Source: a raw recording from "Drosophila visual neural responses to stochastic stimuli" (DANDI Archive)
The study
The authors alter ion channel expression in single neuron types of the fly motion-detection circuit and ask how the timing of excitatory and inhibitory inputs sets the speed tuning of motion detection. Direction-selective T4 cells (light edges) receive excitation from Mi1 and Tm3 and inhibition from Mi4 and the amacrine cell CT1.

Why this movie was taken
It is one of many recordings, made to measure visual responses of neuron types in control and manipulated flies. This living female Drosophila carries a dominant-negative Shaker potassium channel in Mi1; other files are Mi1 controls. Mi1 neurons in the optic lobe express GCaMP6f (brighter when calcium rises; 930 nm excitation). There is one greyscale fluorescence panel. Visual stimuli were used in the session, but what was shown during this clip is not stored; horizontal stripes or uniform flicker are probably stray stimulus light. The clip runs 0 to 59.69 s, 195 frames about 0.31 s apart, each averaging 4 raw frames (raw 633-1412 of 10105), so faster changes are blurred. Times assume 13 Hz; the series header says 3 Hz, taken to be an error. The stored frames appear already motion-corrected (possible black margins and jumps). Contrast is fixed, bleaching is uncorrected, scale is not recorded, and the picture may be rotated or mirrored. No layer or cell part is labelled.

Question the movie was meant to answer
How does calcium in Mi1 neurons vary over time and from place to place during a visual stimulation session when Shaker is disrupted in these cells?

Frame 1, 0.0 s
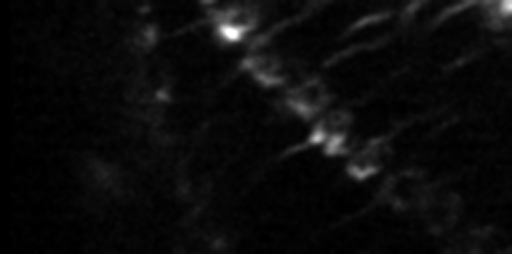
Mi1 neurons, repeated roughly one per medulla column, carry brightness-increase (ON) signals toward the motion detectors. Known work shows that L1 is glutamatergic and that Mi1 responses to brightening are lost without the glutamate-gated chloride channel GluClα; GABA acting through Rdl also contributes, so the sign inversion is shared among several synapses rather than made at L1 to Mi1 alone (PMC6845231). Released from this inhibition when its patch of the visual field brightens, Mi1 depolarizes, calcium enters, and acetylcholine excites T4 dendrites. Shaker normally carries a fast, inactivating potassium current that helps limit and shorten depolarization. Dominant-negative subunits should weaken it, so Mi1 responses might become larger or longer and shift the timing of T4's excitation. That is the experiment's premise, and one manipulated fly without a control cannot test it.

In this frame the Mi1 arbors form a diagonal row of separate clumps, probably neighbouring columns cut at one medulla layer, while thin neurites cross the row as they link layers. Fainter puncta farther along the neurites may be arbors in another layer. Calcium-reporter signal is uneven: one clump near the end of the row is very bright, several are intermediate and others barely rise above background. Some columns may hold more calcium, but GCaMP6f level and depth in the focal plane could produce the same pattern. Only changes over time can separate activity from these static differences.

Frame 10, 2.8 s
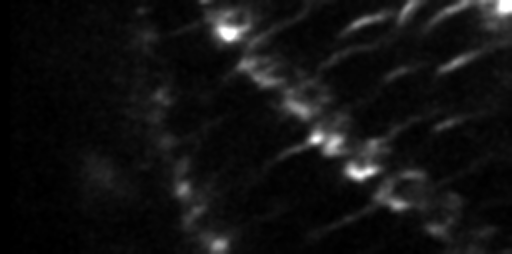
Calcium probably rises in a subset of Mi1 columns, first in one arbor and then abruptly along the row. Most arbors only fluctuate until 2.5 s, but the V-shaped arbor has roughly doubled since 1.5 s. By 2.8 s it gains another half. Its ring-shaped neighbour, in the initially dim end of the row, more than doubles in that single step, and several neurites emerge. The mid-row columns gain a third to a half, while the paired arbors and the very bright clump gain only about a fifth.

The puncta in the other layer beside the same end of the row nearly triple, while those farther toward the other end end close to their starting level. Depolarization spreading through each Mi1 cell would raise calcium in both layers together. Because medulla columns map visual space, brightening in one part of the fly's view could explain the regional pattern, but the stimulus is unknown.

A slight focus shift could also reveal neurites and arbors, though the tissue hardly moves in this frame. Stray light is less likely, since empty background barely rises. Whether the signal decays or persists will help decide.

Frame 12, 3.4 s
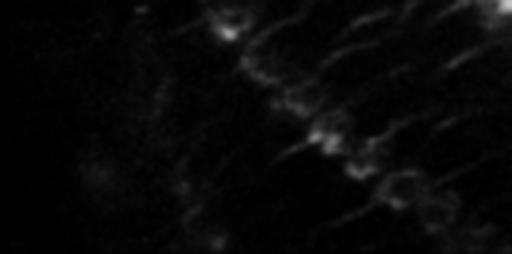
Calcium probably falls across nearly the whole imaged Mi1 population, so the earlier rise was brief. The V-shaped arbor that brightened at 2.8 s dims clearly by 3.1 s and again by 3.4 s, while the paired arbors beside it keep more of their signal. The mid-row columns, the very bright clump and the other layer's puncta fade too, the puncta almost to background.

One explanation is that L1 resumes releasing glutamate as the scene darkens, hyperpolarizing Mi1 through glutamate-gated chloride channels. Calcium channels would then close while pumps and exchangers clear the terminals. A decay over several hundred milliseconds suits GCaMP6f, whose own unbinding slows the apparent fall.

The fall is broader than the rise, reaching columns that had gained little. That could mean widespread darkening, but several thin neurites persist and some arbor outlines change, so a focus shift may contribute. Without a control, the decay says nothing about Shaker.

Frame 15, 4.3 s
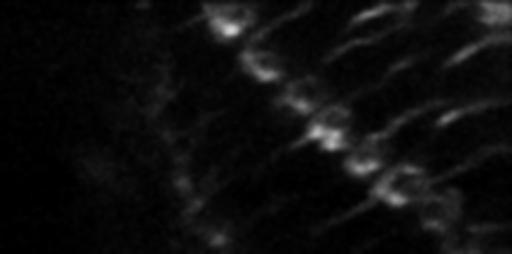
Calcium probably climbs again along the whole row of Mi1 arbors, this time over several frames rather than in one step. At 3.7 s every group of columns rises by about 40 to 75% together, from the ring-shaped arbor to the very bright clump, so no end of the row clearly leads. Afterwards the paired and V-shaped arbors change little, while the ring, the mid-row columns and the clump keep gaining to 4.3 s. Such a shared rise would fit broad brightening of the scene, with less inhibition releasing many Mi1 cells.

The layers part slightly: the other layer's puncta are highest at 3.7 to 4.0 s and lose about a sixth by 4.3 s while the row stays bright. Calcium could clear faster there, but tissue movement is a strong alternative from 4.0 s on: the brain shifts, neurites become longer and more continuous, a ring sharpens above the paired arbors, and a separate bright structure beyond the neurites loses nearly half its signal. The common rise at 3.7 s comes before most of this movement, so it is the better evidence for activity; the later gains are not.

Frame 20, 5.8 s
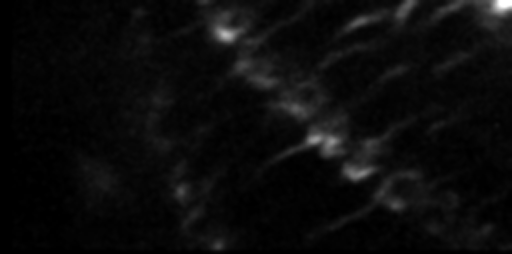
Calcium probably falls in many Mi1 columns at the end of this interval, after a brief, uneven rise that is harder to interpret. The row mostly holds or drifts down until 4.9 s. At 5.2 s the V-shaped arbor and the very bright clump brighten abruptly, while the paired and ring-shaped arbors gain little. The tissue changes focal depth at the same moment: the small ring above the paired arbors blurs, neurites shorten and the compact core beyond them returns. This rise therefore cannot be assigned to calcium alone.

The decline is better evidence. From 5.2 to 5.8 s the V-shaped and paired arbors dim while largely keeping their outlines, and the compact core stays bright, so a uniform loss of signal is unlikely. The ring-shaped arbor fades strongly, mostly after 5.5 s, and the other layer's puncta weaken too. Renewed L1 inhibition with calcium clearance would fit, although residual movement may exaggerate differences between columns.

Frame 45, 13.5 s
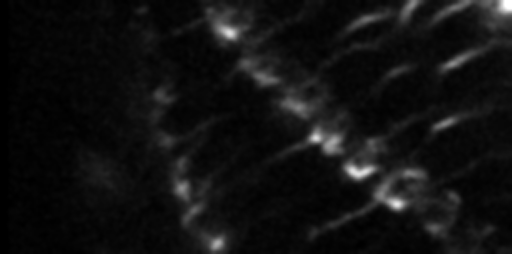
Calcium in the Mi1 population makes one more partial rise, falls everywhere, then returns at different times in different groups of columns. At 6.8 s the V-shaped arbor gains about half over its 5.8 s level and the ring-shaped arbor nearly doubles, with the ring-side puncta following. By 8.3 to 8.6 s nearly all arbors and neurites are dim but keep recognizable outlines. A diffuse background patch loses less than they do, so a broad calcium drop fits better than lost illumination.

By 9.8 s the very bright clump, mid-row columns and V-shaped arbor have recovered, while the ring stays dim apart from a weak gain at 11.1 s. The ring and the nearest puncta begin to rise at 12.9 s. At 13.2 s the ring holds that gain while the clump loses nearly half its signal, and at 13.5 s the ring more than doubles with its neurite and the puncta. The clump ends below its 12.6 s level. Such timing supports depolarization spreading between layers within columns. Broad darkening followed by local brightening, first in one part of the fly's view and then in another, could produce the sequence through L1.

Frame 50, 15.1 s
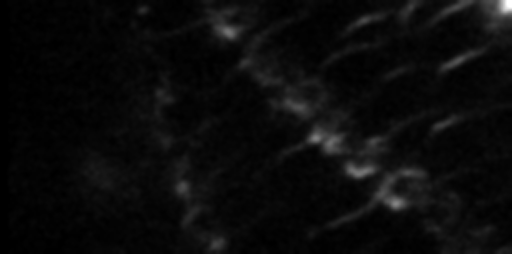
Calcium probably declines across most Mi1 columns, outlasting the rise at 13.5 s by about a second before the clearest drop at 15.1 s. The ring-shaped arbor holds its full signal and the V-shaped arbor nearly all of it through 14.2 s. Both lose about a quarter at 14.5 s, change little at 14.8 s, then dim further without losing their outlines. The very bright clump and mid-row columns fade too, as does the arbor just beyond the ring, which peaked slightly later, at 13.8 s. The other layer's puncta also end at about half their 13.5 s level, so both layers again share the direction of change. Waning ON drive or renewed inhibition, followed by calcium clearance, would fit this population-wide fall.

The way down is stepped, with drops at 14.5 and 15.1 s shared by arbors, puncta and neurites. The tissue stays in place through these steps, and the compact core and diffuse patch fall much less than the arbors, so movement or a change in excitation is unlikely to be the main cause. ON drive probably weakens in stages, although a small focus change cannot be excluded.

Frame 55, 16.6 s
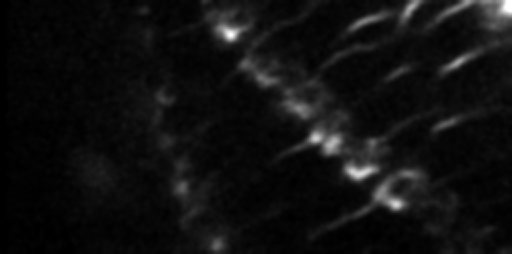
Calcium probably rebounds across most Mi1 columns by the end of this interval, after dropping to its lowest point here at 16.0 s. From 16.0 to 16.6 s the V-shaped, ring-shaped and paired arbors, the mid-row columns and the very bright clump all roughly double or more in two steps with recognizable outlines. Broad brightening that relieves inhibition could drive so many columns together.

The gain is uneven. The other layer's puncta rise above their 15.1 s level but reach only about 60% of their 13.5 s level beside the ring, while the V-shaped arbor regains all of it; the arbor just beyond the ring stays dim. A uniform increase in excitation does not explain this. Some columns and one layer may gain less calcium.

A briefer rise comes at 15.4 s, when nearly everything brightens and then dims again within one frame. GCaMP6f fluorescence can halve in under 100 ms in vitro at 37 °C (PMC5138832), so so short a peak could be calcium if entry stops quickly, and the tissue moves little. Brief ON drive is therefore plausible, though a small focus change could add to it.

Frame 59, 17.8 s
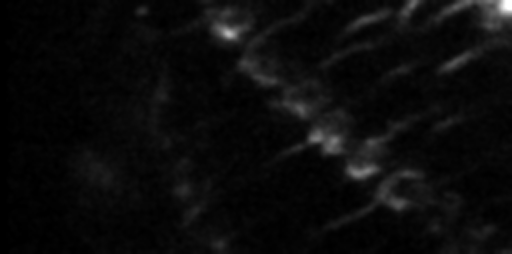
Calcium in the Mi1 columns probably does not hold the 16.6 s rebound: it dips by 16.9 s, recovers unevenly by 17.5 s and falls again by 17.8 s. The V-shaped arbor slightly exceeds its earlier level at 17.5 s and the paired arbors and very bright clump recover fully, but the ring-shaped arbor only partly does. The other layer's punctum nearest the ring's end also stays weak, so the two layers may again be following regional input together. Fluctuating scene brightness, passed through L1, could drive this.

The final fall removes about 40 to 50% of the signal from the paired, V-shaped and ring-shaped arbors while their outlines and positions hold. The diffuse background patch loses only about a fifth, which argues against a simple excitation loss. Several neurites fade too, as expected if calcium falls throughout each cell, although a small focus change may contribute.

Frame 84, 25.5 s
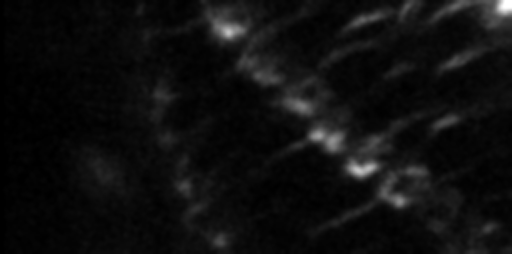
Calcium in the Mi1 columns probably repeats the earlier sequence: a population-wide fall, then recovery in one group of columns before another. By 18.8 to 19.1 s nearly every arbor and neurite has dimmed; the ring-shaped arbor is faint but keeps its outline, while the very bright clump holds much of its signal. The clump, mid-row, paired and V-shaped arbors regain signal together at 20.0 s, dip, and rise again to 21.5 s, while the ring stays dim.

All these columns then sink to a second low at 22.5 s. At 22.8 s the ring triples in one step, together with its neurite and the nearby puncta of the other layer, and the V-shaped arbor rises fourfold; both gain more by 23.1 s. The tissue moves only afterwards, at 23.7 to 24.0 s, so movement did not produce this rise.

The same order followed the 8.3 s low, which makes random focus drift less likely and suggests a recurring stimulus, perhaps one that brightens different parts of the fly's view in turn. Two cycles cannot establish a period.

By 25.5 s the puncta have lost about a third of their signal while the ring and V-shaped arbors keep nearly nine tenths. Faster calcium clearance in that layer could explain this, but focus remains an alternative.

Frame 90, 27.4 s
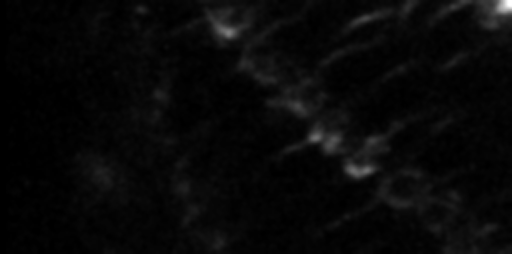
Calcium probably falls across the Mi1 columns again, but the column that rose last now falls first. At 25.8 s nearly the whole row brightens once more, though neurites sharpen too and the other layer's puncta gain little, so focus may inflate this step. The ring-shaped arbor then drops clearly by 26.2 s and keeps fading to a thin outline. The very bright clump declines more gradually, while the V-shaped and paired arbors hold much of their signal until 27.1 s before dropping at 27.4 s.

This staggered decline argues against lost excitation as the main cause. ON drive probably ends sooner in the ring's part of the view, with calcium pumped out over the following second. A stimulus sweeping once across the columns, giving each an equally long response, would not predict this order. Differences in calcium clearance or reporter level between cells could also contribute.

The puncta fade almost to background by 27.4 s, so both layers fall together, but the neurites also weaken, leaving the size of the last drop uncertain.

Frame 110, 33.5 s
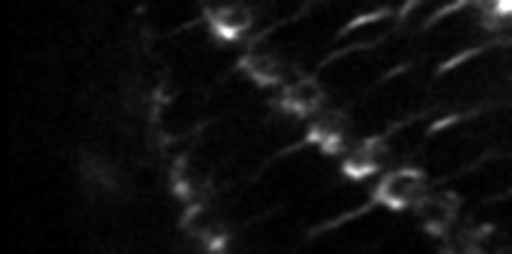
The Mi1 columns probably go through the same sequence a third time: calcium falls everywhere, returns along most of the row, and reaches the ring-shaped arbor last. At 28.3 s nearly every arbor is dim. The very bright clump recovers strongly by 29.5 to 30.5 s, and the V-shaped, paired and mid-row arbors climb, with dips, to 31.4 s, while the ring stays a faint outline. After a shared dip at 32.6 s, the ring begins to rise at 32.9 s and brightens sharply by 33.5 s with its neurite and the nearby puncta of the other layer, so depolarization probably again engages both layers.

The ring's rises, beginning near 12.9, 22.8 and 32.9 s, are about 10 s apart, and the 2.8 s rise at this end of the row fits too. This strengthens the case for a repeating stimulus that brightens different parts of the fly's view at different times, although its content remains unknown. Periodic brain movement is less likely, because the V-shaped and paired arbors keep their outlines, but sharper neurites may exaggerate the last step.

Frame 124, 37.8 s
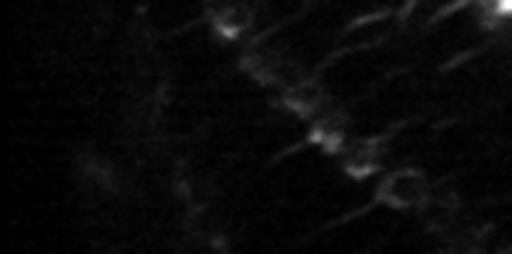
Calcium in the Mi1 columns probably wanes after the third late rise, rebounds briefly, then collapses. From 33.5 to 35.7 s the V-shaped and ring-shaped arbors, the very bright clump and the other layer's puncta fade gradually. This is slower than GCaMP6f decay alone, so some calcium entry probably continues. Weaker Shaker current could prolong it, but so could lasting ON drive, and there is no control.

At 36.3 s the V-shaped arbor nearly regains its 33.5 s level and the paired arbors match or exceed theirs. The puncta recover only partly and the arbor beyond the ring stays dim, so uniform excitation change is unlikely, though sharper outlines may inflate the gain. Comparable rebounds at 16.6 and 25.8 s also came about 3 s after the ring's rise, suggesting another repeated stimulus feature.

By 37.8 s the ring has lost more signal than the paired arbors, and the puncta are nearly gone. Renewed L1 inhibition fits, although many neurites fade too.

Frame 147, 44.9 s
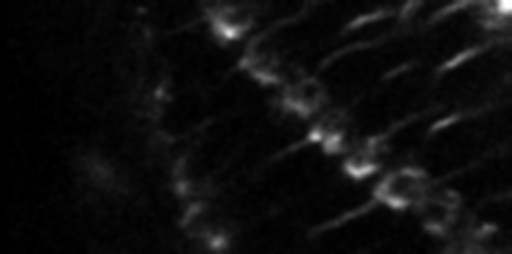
The Mi1 columns probably complete a fourth cycle, with calcium falling everywhere, recovering first toward the very bright clump and reaching the ring-shaped arbor last. From 38.2 to 39.7 s nearly every arbor is faint while the diffuse background patch persists. The clump and the paired and V-shaped arbors partly recover from 40.0 s and peak at 40.9 s, but the ring stays a dim outline. A rise along the row at 42.5 s is less certain, because the tissue shifts in that frame.

The ring's late response begins at 42.8 s, once the tissue has nearly settled. The ring, its neurite and the arbor beyond it brighten through 43.1 s, and the nearby puncta of the other layer more than double, again consistent with depolarization engaging both layers. A shared dip at 43.7 s interrupts the response. By 44.0 s the ring has more than regained its level, and it peaks at 44.9 s, while the clump only returns to its 42.5 s level. This suggests regional ON drive that pauses briefly.

This late rise starts about 10 s after the one near 32.9 s, so the regular spacing holds and strengthens the repeating-stimulus explanation.

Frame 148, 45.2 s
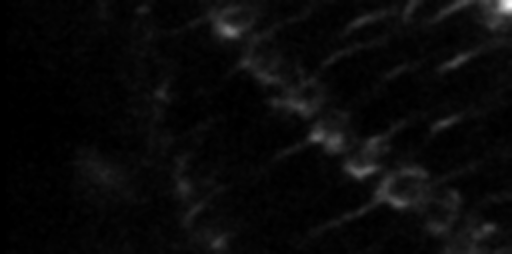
Calcium probably falls across the Mi1 columns straight after the peak of the fourth late response. In a single frame the paired, V-shaped and ring-shaped arbors, the very bright clump and the other layer's ring-side puncta all lose about 40 to 50% of their signal while keeping their outlines. If ON drive paused, calcium entry could stop while pumps clear the cells. A loss this large within 0.31 s is possible for GCaMP6f, but would require entry to fall sharply.

Tissue movement is unlikely to be the main cause: the row stays in place, although small details such as the outline of one mid-row arbor change. The compact core and the diffuse background patch lose only about a fifth, so lost excitation alone cannot explain the larger fall in the arbors. A still deeper shared dip at 43.7 s, partway through this response, recovered by the next frame, so this drop may not be the true end of the response.

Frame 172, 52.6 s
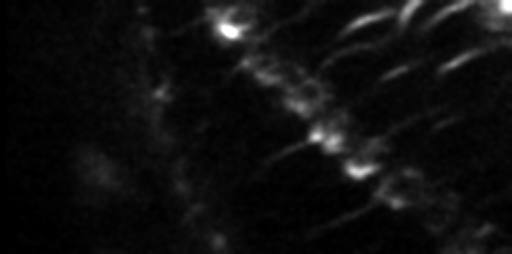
Calcium in the Mi1 columns rebounds briefly, falls, and then starts a fifth cycle that again recovers first away from the ring-shaped arbor. Signal stays low until 46.5 s, but at 46.8 s the ring gains about half and the V-shaped arbor more, with the paired arbors, the clump and the ring-side puncta. This peak lasts about one frame, about 4 s after the ring's rise began, like the rebounds in earlier cycles. By 47.7 to 48.0 s nearly every arbor is faint.

By 48.9 s the very bright clump, mid-row columns and V-shaped arbor rise, while the ring and its neurite dim further. These opposite changes argue against a uniform excitation change and fit regional ON drive, with some columns released from inhibition while the ring's column stays inhibited.

The recovered columns fluctuate upward until 52.0 s and dip at 52.3 s. The clump, mid-row and paired arbors then roughly double and the V-shaped arbor gains more by 52.6 s. In the same frame the ring starts to rise, though still to only about half of its usual late level, and the other layer's nearby puncta stay weak. The ring's late response is therefore only beginning, about 10 s after its last start at 42.8 s.

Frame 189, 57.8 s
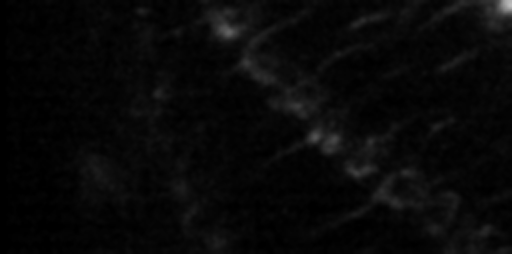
The Mi1 columns probably complete the fifth cycle. The ring-shaped arbor's late response peaks at 53.2 s, when the ring, its neurite, the arbor beyond it and the nearby puncta of the other layer all at least double from 52.6 s. The very bright clump loses about a fifth over the same time. By 53.5 s all are falling, but the ring stays well above its 52.6 s level and the clump below. Opposite changes within one row argue against a uniform excitation change and fit ON drive passing from one region of columns to another.

The response is broken by a shared dip at 53.8 s and a recovery by 54.8 s. Calcium falls again to 55.4 s, climbs back in both layers by 56.0 to 56.9 s and collapses by 57.8 s. This rebound comes about 4 s after the ring's rise began, supporting a second repeated stimulus feature. Broad brightening, then darkening that restores inhibition, could drive it. The diffuse background patch largely persists through the collapse, but neurites beside the clump change outline, so focus may exaggerate the loss.

The five late rises that began near 12.9, 22.8, 32.9, 42.8 and 52.6 s are evenly spaced at about 10 s. Shaker's contribution remains untestable without a control.

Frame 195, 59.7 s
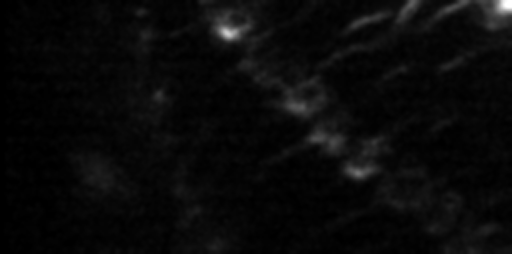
The Mi1 columns probably begin a sixth cycle, with calcium rising away from the ring-shaped arbor while the ring's own column stays low. The ring and its neurite fade by 58.5 s and are barely visible at 59.7 s, and the nearest puncta of the other layer stay at their low level. Meanwhile the very bright clump, a mid-row arbor and the V-shaped arbor climb to 59.1 s and keep part of the gain; the paired arbors change little. Inhibition could be easing in some columns while it still restrains the ring's column.

The peak at 59.1 s is partly uncertain: even the ring sharpens briefly, and the compact core beyond the neurites loses about half its signal through 59.4 s, so the tissue moved. At 59.7 s the core has returned, the clump, mid-row and V-shaped arbors remain above their 57.8 s level, and the ring is below it.

The clump's six early recoveries, from 9.8 to 59.1 s, also average about 10 s apart, supporting a repeating stimulus. The clip ends before any late ring response, and Shaker's effect remains untested without controls.

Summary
Mi1 neurons carry ON signals from the lamina to motion detectors. Known work shows that brightening lowers glutamatergic drive from L1, and that GluClα and the GABA receptor Rdl together make Mi1 an ON cell (PMC6845231). Mi1 then depolarizes, calcium enters and acetylcholine excites T4. Here, GCaMP6f signal in a row of probable columnar arbors repeatedly fell and returned.

After population-wide lows near 8.6, 18.8, 28.3, 39.4 and 48.0 s, the very bright clump recovered first, near 9.8, 20.0, 29.5, 40.0 and 48.3 s, with partial recovery in the columns between. The ring-shaped arbor began to rise later, at 2.8, 12.9, 22.8, 32.9, 42.8 and 52.6 s, together with nearby puncta in another layer and usually its neurite. That suggests depolarization engaged both layers. A rebound followed each of these rises, and then nearly all columns fell together. By 59.7 s a sixth early recovery had begun, with the ring dim as at 0.0 s. A repeating stimulus reaching different parts of the fly's view at different times is the likeliest driver. The tissue clearly moved only briefly (4.0 to 4.9, 23.7, 42.5 and 59.1 s).

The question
The movie answers this partly. Mi1 calcium varies in cycles of 10 s, if 13 Hz is correct. The very bright clump leads the ring by about 3 to 4 s; columns between them respond partly with the clump and fully with the ring. The best evidence is opposite change within one row: at 48.9 s the clump and V-shaped arbor are rising while the ring dims, and from 52.6 to 53.2 s the ring doubles while the clump dims. Frames at 25.5, 44.9 and 59.7 s show the ring bright, bright, then nearly absent. A control fly's recording also shows cycles of about 10 s in several arbors, so the rhythm does not need Shaker disruption. Unknown stimuli, reporter level, focus and averaging prevent comparison of amplitudes or kinetics, so neither visual tuning nor Shaker's effect can be judged.

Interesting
1. The ring's column stays low or dims while other columns rise (48.9, 59.1 to 59.7 s). It could be seeing darkness, or its receptive-field surround could be suppressing it. I am fairly confident of the opposition, but not of its cause. Mapping receptive fields with small spots and annuli would separate these.

2. A rebound follows the start of each ring rise by about 3 to 4 s (6.8, 16.6, 25.8, 36.3, 46.8, 56.9 s). Its regular return favours a second stimulus feature over variable circuit state. Confidence is fairly high in the timing, lower in the size. Repeating a known stimulus while tracking behaviour and a calcium-insensitive fluorophore would test this.

3. Frame-to-frame flicker is shared along the row, but the ring follows it strongly only in its own bright phase (about 0.8 of the V-shaped arbor's proportional change, against 0.3 when dim). A uniform excitation change would affect both phases equally, so much of it is probably fast ON drive. Confidence is moderate, because small focus changes remain possible. A stimulus record or a calcium-insensitive fluorophore would decide.

4. The other layer's puncta rise with the ring but, averaged over the cycles, fade sooner: about 5 s into each cycle counted from the clip's start they are near 70% of their peak, and the ring near 90%. Mi1 compartments may differ in calcium entry or clearance. Confidence is low, since depth and reporter level differ. Volumetric imaging of single labelled Mi1 cells with voltage and calcium reporters, in control and Shaker-disrupted flies, would help.

